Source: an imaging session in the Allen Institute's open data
# Shuffling in place drives the inhibitory cells of visual cortex as hard as walking does

The mouse in this session hardly ran. Mostly it sat, watched flashing stripes and licked hopefully every few seconds. Now and then it shuffled for ten seconds or so, rocking its wheel back and forth and making no headway. A measure of forward speed would count those moments as rest. Yet nine in ten inhibitory neurons in its primary visual cortex lit up, as strongly as when it really walked.

Beneath that shared surge the cells differed by depth. Those that followed the stripes were commonest deep down and near the surface, while a band in between responded most to movement. The population also signalled changes in the stripes that the mouse never reported, and a failed guess excited some of its cells more than a drink of water did.

## The circuit and the experiment

Cortical inhibitory neurons release GABA and fall into several families. From other work, parvalbumin cells restrain the cell bodies of excitatory neurons, and somatostatin cells restrain their dendrites. VIP cells, common in upper layer 2/3, mostly inhibit other inhibitory cells. Layer 1 has its own types, including neurogliaform cells. More activity among these neurons therefore need not mean more inhibition of the cortex's output.

Here all the families carried the calcium indicator jGCaMP8s, so any family name given to a recorded cell is a guess. Eight planes, from 30 to 316 µm deep, were imaged about 11 times a second for an hour in one four-month-old male. They run from layer 1 to roughly the top of layer 4. This account covers 328 cells lying well inside a field 400 µm wide. Activity is given as a percentage of each cell's resting fluorescence, which includes some background glow, so the values err low.

The mouse was at an early stage of learning to detect change. A grating appeared for 250 ms, followed by 500 ms of blank screen, and repeated until it turned by a right angle. Licking at that change earned water, and licking too soon postponed the change. There were 4,799 flashes and 188 changes.

For 40 minutes the mouse mixed looking with guessing, starting a bout of licks about every 3.7 s. When it was sitting and had waited three to six seconds, it licked at 92% of changes but also at 45% of repeats. Then it almost stopped guessing, and reported only 27 of the last 101 scored changes.

## 1. The cells register movement, with or without travel

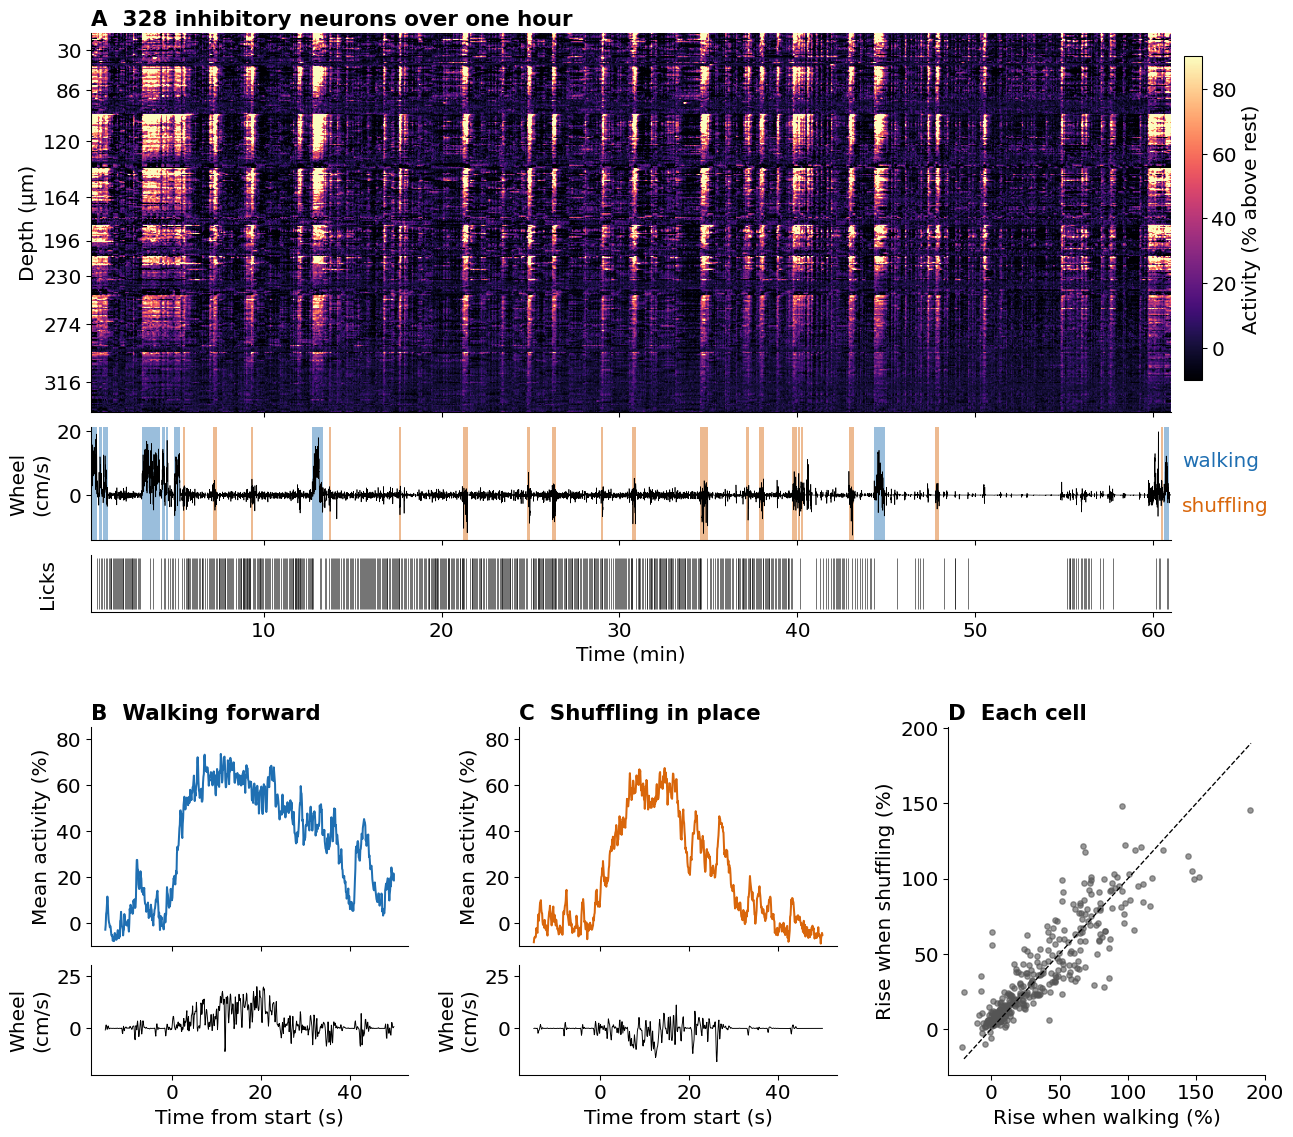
The bright vertical bands in panel A are spells of movement. There were 31 lasting at least five seconds, filling 14% of the hour. Of the 328 cells, 297 became reliably more active in them and only two became less active. The median cell brightened by 29%, and 13 cells more than doubled in brightness.

Ten spells were forward walks, averaging 5.2 cm/s. Nineteen were shuffles, with a net speed of −0.4 cm/s. Shuffles are known only from the wheel and could include grooming or stepping back. Panels B and C show one strong example of each kind.

The median cell rose by 28% in walks and by 29% in shuffles, and the same cells led in both (correlation across cells 0.88; panel D). Population activity correlated only 0.37 with forward velocity, but 0.70 with the amount of wheel motion in either direction. It grew with that motion up to about 3 cm/s and little further. It trailed the wheel by about 0.3 s and fell by half within two seconds of a spell's end.

A shift of focus is an unlikely explanation. It should brighten some cells and dim others, yet cells that brightened as the focus slowly drifted and cells that faded were recruited equally often. Glow from the surrounding mesh of inhibitory fibres matters somewhat: with all of it subtracted, 257 cells still rose and 30 fell.

Locomotion is known to activate VIP, somatostatin and parvalbumin cells during visual stimulation (Pakan et al., 2016, eLife). Axons that deliver acetylcholine to visual cortex signal whether a mouse is moving better than how fast (Yogesh and Keller, 2024, eLife). Such an on-or-off arousal input would explain why a shuffle is as good as a walk. Arousal was not measured here, so it cannot be separated from the movement itself.

## 2. A band of movement cells lies between two visual bands

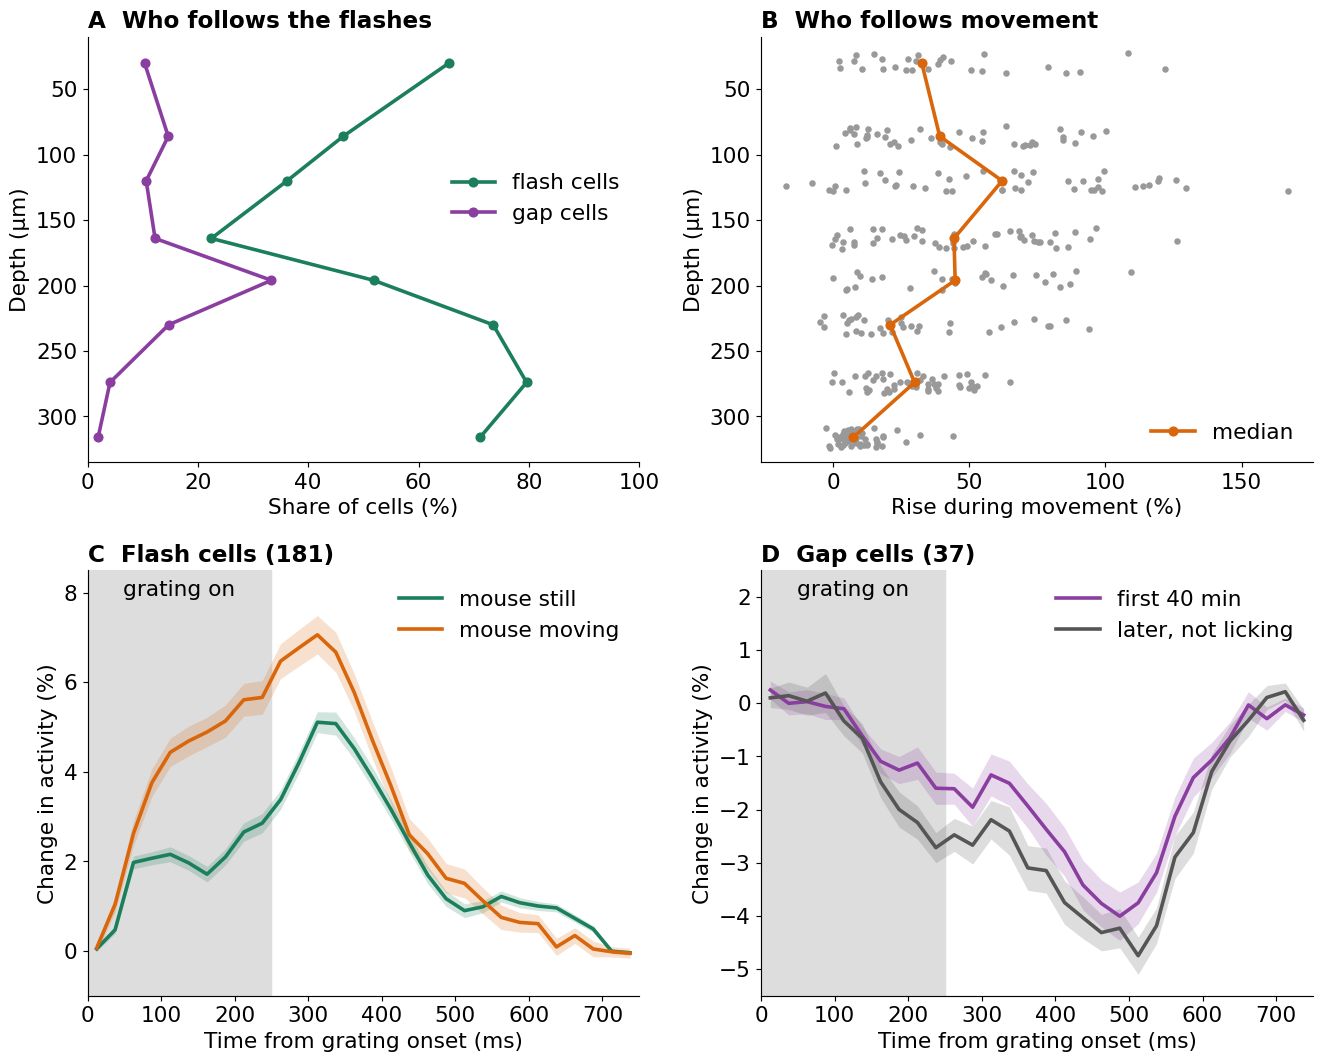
While the mouse sat still, 181 cells (55%) were excited by the repeated gratings. These "flash cells" made up 66% of the cells at 30 µm, in layer 1, only 22% at 164 µm, and 75% at 230–316 µm (panel A). The surrounding glow follows the flashes with the same depth profile. With all of it removed, 113 flash cells remain and the dip is shallower, at about 38%, 20% and 43%.

Movement had roughly the opposite profile (panel B). The median rise was 33% at 30 µm, 49% at 120–196 µm and 7% at 316 µm. Deep cells stood out less from their background, which probably exaggerates that last drop. Across the population, cells with larger flash responses tended to have smaller movement responses (rank correlation −0.42).

Fifty-seven cells (17%) seemed to respond to nothing shown. They had no clear flash response, preferred grating or response to change. They were far from silent: 53 rose with movement, by a median of 45% across the group. They had small cell bodies, and 36 lay at 86–164 µm. Their indifference depended on state: six weakly followed the flash rhythm in the still mouse, and 24 in the moving mouse.

The likely cause of the layering is a changing mix of families. In genetically identified cells, parvalbumin and somatostatin neurons that respond to gratings are almost always excited, whereas VIP cells give mixed responses and are mostly more active during running (Bugeon et al., 2022, Nature). A middle band rich in VIP cells, above a band rich in the other two families, would produce much of this pattern.

## 3. In a still mouse, flash cells peak after the grating has gone

Flash cells answered a repeated grating in two steps (panel C above). Within about 50 ms they rose to a low plateau of about 2%. A second rise then carried them to about 5% at 310 ms, some 60 ms after the screen had gone blank. Of the 181 cells, 162 peaked after the grating ended.

Movement mainly enlarged the first step. The response during the grating doubled to 4.3%, and four in five flash cells shared in the increase. Activity around the late peak averaged 6.4% instead of 4.8%, so the second step added no more than before. Shuffling and walking had similar effects, giving 4.1% and 4.6% during the grating. Giving up on the task had almost none: late in the hour, far from any lick, the two steps still measured 2.2% and 4.5%.

One plausible reading is that the resting cortex cuts short its response to a familiar grating, while arousal lets the response continue. The second step probably includes a response to the grating's disappearance. It begins at about 200 ms, however, while the grating is still on, so delayed excitation from the local network may contribute too. With only one flash duration, the two cannot be separated.

## 4. A small group dips after each flash and recovers before the next

Thirty-seven cells (11%), or about 50 on a looser criterion, kept a different rhythm (panel D above). These "gap cells" sank by about 4% over the half second after a repeated grating appeared, reaching their lowest in the middle of the blank gap. They then recovered sharply before the next grating. Thirty-one of the 37 lay between 86 and 230 µm, and movement drove them strongly, by a median of 55%. The fibres around them showed no comparable rise in the gap, so the signal is their own.

They resemble VIP cells in mice well trained on this task with photographs. Those cells are suppressed by familiar images and ramp up between them (Garrett et al., 2020, eLife). This session shows a similar rhythm already at the grating stage of training. The related Sncg family would fit too, since its cells are suppressed by gratings and more active during running (Bugeon et al., 2022).

The rise could be taken for anticipation of a chance to earn water, but two observations argue against that. It was at least as large after the mouse stopped guessing: all 18 gap cells that could be recognised from the first 40 minutes alone kept it. It also levelled off about 75 ms before the next grating, instead of climbing to meet it. Release from inhibition fits better, since gap cells turned upward just as the flash cells' late peak died away. No flashes were omitted, so a role for expectation remains untested.

## 5. Changes are signalled even when the mouse misses them

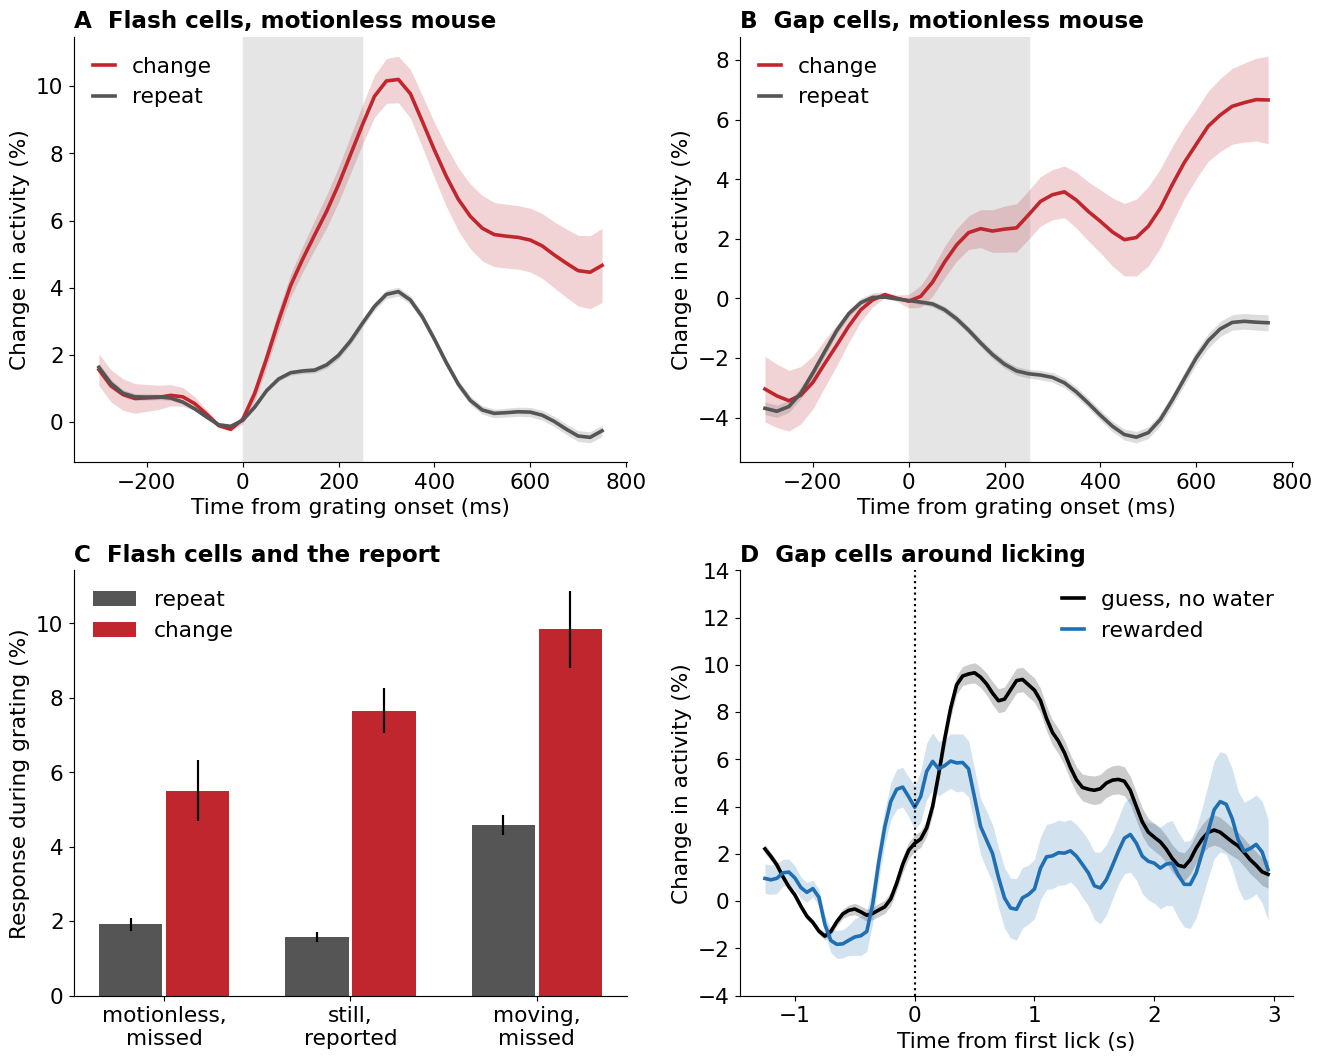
On 36 changes late in the hour, the mouse neither licked nor moved the wheel. Flash cells still responded almost three times as strongly as to a repeat, 5.5% against 1.9% during the grating (panel A). Gap cells, on average, reversed their sign. At the time of the late peak, a repeat had lowered them by 2.6%, whereas a change had raised them by 3.9% (panel B).

Over all changes in the sitting mouse, about 100 cells responded more to a grating when it was new than when it was repeated. Almost none responded less. The difference appeared within 240 ms, well before the typical correct lick at about 410 ms. The next flash evoked no extra response, although the raised activity took about 1.5 s to fade. The simplest mechanism is that inputs tuned to the repeated orientation adapt, and the turned grating recruits fresh ones. In gap cells, this fresh excitation would outweigh the usual suppression.

Reported changes drew a larger response, 7.7%, than motionless misses (panel C). Within the last 20 minutes the difference was smaller (6.7% against 5.3%), and uncertain after allowing for starting level and wheel motion. The 26 changes missed while moving drew at least as much as reported ones, nearly 10%. Repeats were also larger then, so the change itself added no more.

In the first 40 minutes the mouse reported 51 of 54 changes when sitting, 6 of 10 when shuffling and 2 of 14 when walking. Those 14 came from just two stretches, but guesses also dropped tenfold during walks. Walking thus nearly abolished licking of any kind while the inhibitory cells went on signalling the change. Those failures probably arose beyond this circuit, in whether the mouse was prepared to act.

Nor did wrong guesses look like imagined changes. Repeats that provoked a lick drew a response of 2.3%. That was about one percentage point above comparable ignored repeats, and far below a real change.

## 6. Guesses send a pulse through the population, and water adds little

In the first 40 minutes, the mouse's habit of guessing gave the circuit a rhythm of its own. Across 376 isolated unrewarded lick bouts, 300 of the 328 cells rose, by 8% on average, peaking half a second after the first lick. A guess was a bigger event than a repeated grating.

The tongue was probably not the cause. In 97% of guesses the wheel also twitched, and 25 twitches without any licking produced a pulse of similar size, 10%. Yet a cell's response to a guess barely predicted its response to a long movement spell (correlation below 0.2). The quarter of cells most driven by spells rose by 79% in them but only 8% at a guess. The least driven quarter rose by 5% in both. Brief stirring recruits the population fairly evenly, whereas sustained movement singles out cells whose signal builds over seconds.

Rewarded bouts in that period contained a median of 17 licks in three seconds, against two for a guess, but brought no larger pulse. Gap cells showed the sharpest contrast (panel D above). Between 0.5 and 1.25 s after the first lick they stood 8.7% above their starting level following a guess, and only 1.4% above it during drinking. Allowing for starting level, waiting time and wheel motion, 22 of the 37 gap cells were reliably less active with water than without. Only 11 cells in the whole population were more active.

This near-indifference to water did not last. In the final 20 minutes, when a reward drew only about six licks, gap cells rose by about 7% after it, against 12% after the few remaining guesses.

The weak early response is unexpected if gap cells are VIP cells, because reward and punishment activate most VIP cells across the cortex during early learning of an auditory task (Szadai et al., 2022, eLife). Perhaps settling down to drink eagerly ends a brief state of alertness. Water always came with a new grating here, so the comparison cannot isolate reward itself.

## 7. Inhibitory cells distinguish more than orientation

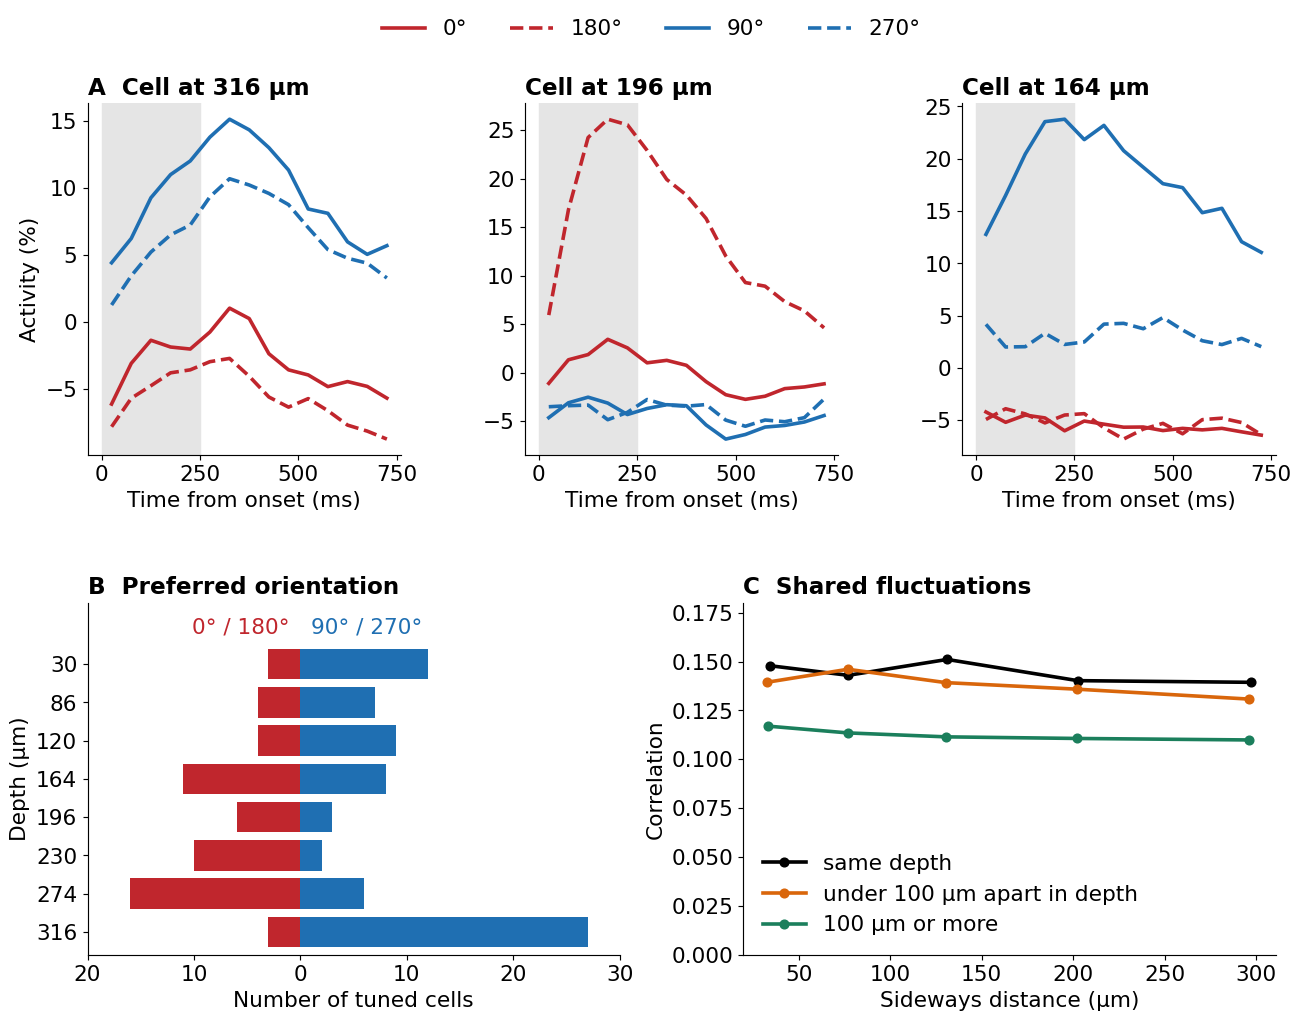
Inhibitory neurons are generally described as weakly tuned. Even so, 131 cells (40%) reliably preferred one of the two orientations, typically by about 6% of resting fluorescence. Preferences held between the early and late parts of the session (correlation 0.83).

More surprisingly, 78 cells (24%) distinguished a grating from the same grating turned by 180°. A few responded to essentially one of the four stimuli (panel A, middle and right). A half turn leaves orientation unchanged and presumably shifts where the light and dark bars fall. These cells probably receive input from a biased sample of light-sensitive and dark-sensitive positions, instead of averaging over all their neighbours. The population identified which of the four gratings was showing on about 95% of repeated flashes held out for testing, against 28% with shuffled labels.

Orientation preference formed no patches across the cortical surface, but it varied with depth (panel B). The 90° orientation was preferred by 27 of 30 tuned cells at 316 µm and by 12 of 15 at 30 µm. Both biases survived full removal of the surrounding glow, while the opposite lean at 230–274 µm was less consistent. A biased thalamic input is one possible cause. Another is simply where the bars' edges fell in this one patch of the visual field.

## 8. Cells fluctuate together across the field, with smaller teams in layers

In the sitting mouse, with the effects of the gratings and wheel twitches set aside, pairs of cells still fluctuated together from flash to flash. Their mean correlation was 0.13, or 0.08 with all surrounding glow removed. The cells most involved were those most driven by movement (rank correlation 0.77). This suggests that the input behind the large surges keeps wavering during rest.

Sideways distance barely mattered (panel C). Pairs less than 80 µm apart correlated at 0.13, and pairs more than 250 µm apart at 0.12. Correlation fell from 0.14 for neighbouring planes to 0.10 for planes at least 200 µm apart, but largely because the deepest cells shared little with any partner. Gap cells correlated at 0.20, only a little more than other cells driven equally by movement.

Beneath the common fluctuation lay smaller teams. Twelve groups of 5 to 19 cells, 121 in all, acted together in the first half hour. In the second half hour their members still correlated at 0.19 beyond the common fluctuation, against almost zero for random cells from the same planes. Team members were nearly as scattered sideways as any two cells, 160 µm apart against 172 µm, but only about half as far apart in depth. Most cells belonged to no clear team.

Cells of the same genetic subtype are known to correlate more strongly with each other (Bugeon et al., 2022). These teams may be such subtypes, each spread through its own layer and bound by common input or electrical coupling.

## How far this goes

These are calcium signals from one mouse on one day, so they show neither spikes nor the effect of learning itself. The indicator sums sustained activity, which flatters long movement spells relative to brief flashes. The focus drifted by 4 to 11 µm, so slow changes in resting brightness were not interpreted. The edge of the field was left out, because the tissue seemed to slide sideways.

Within those limits, the session shows an inhibitory population governed first by whether the animal is stirring. Its visual signals ride on that state, differ by depth and persist when the mouse stops reporting what it sees.

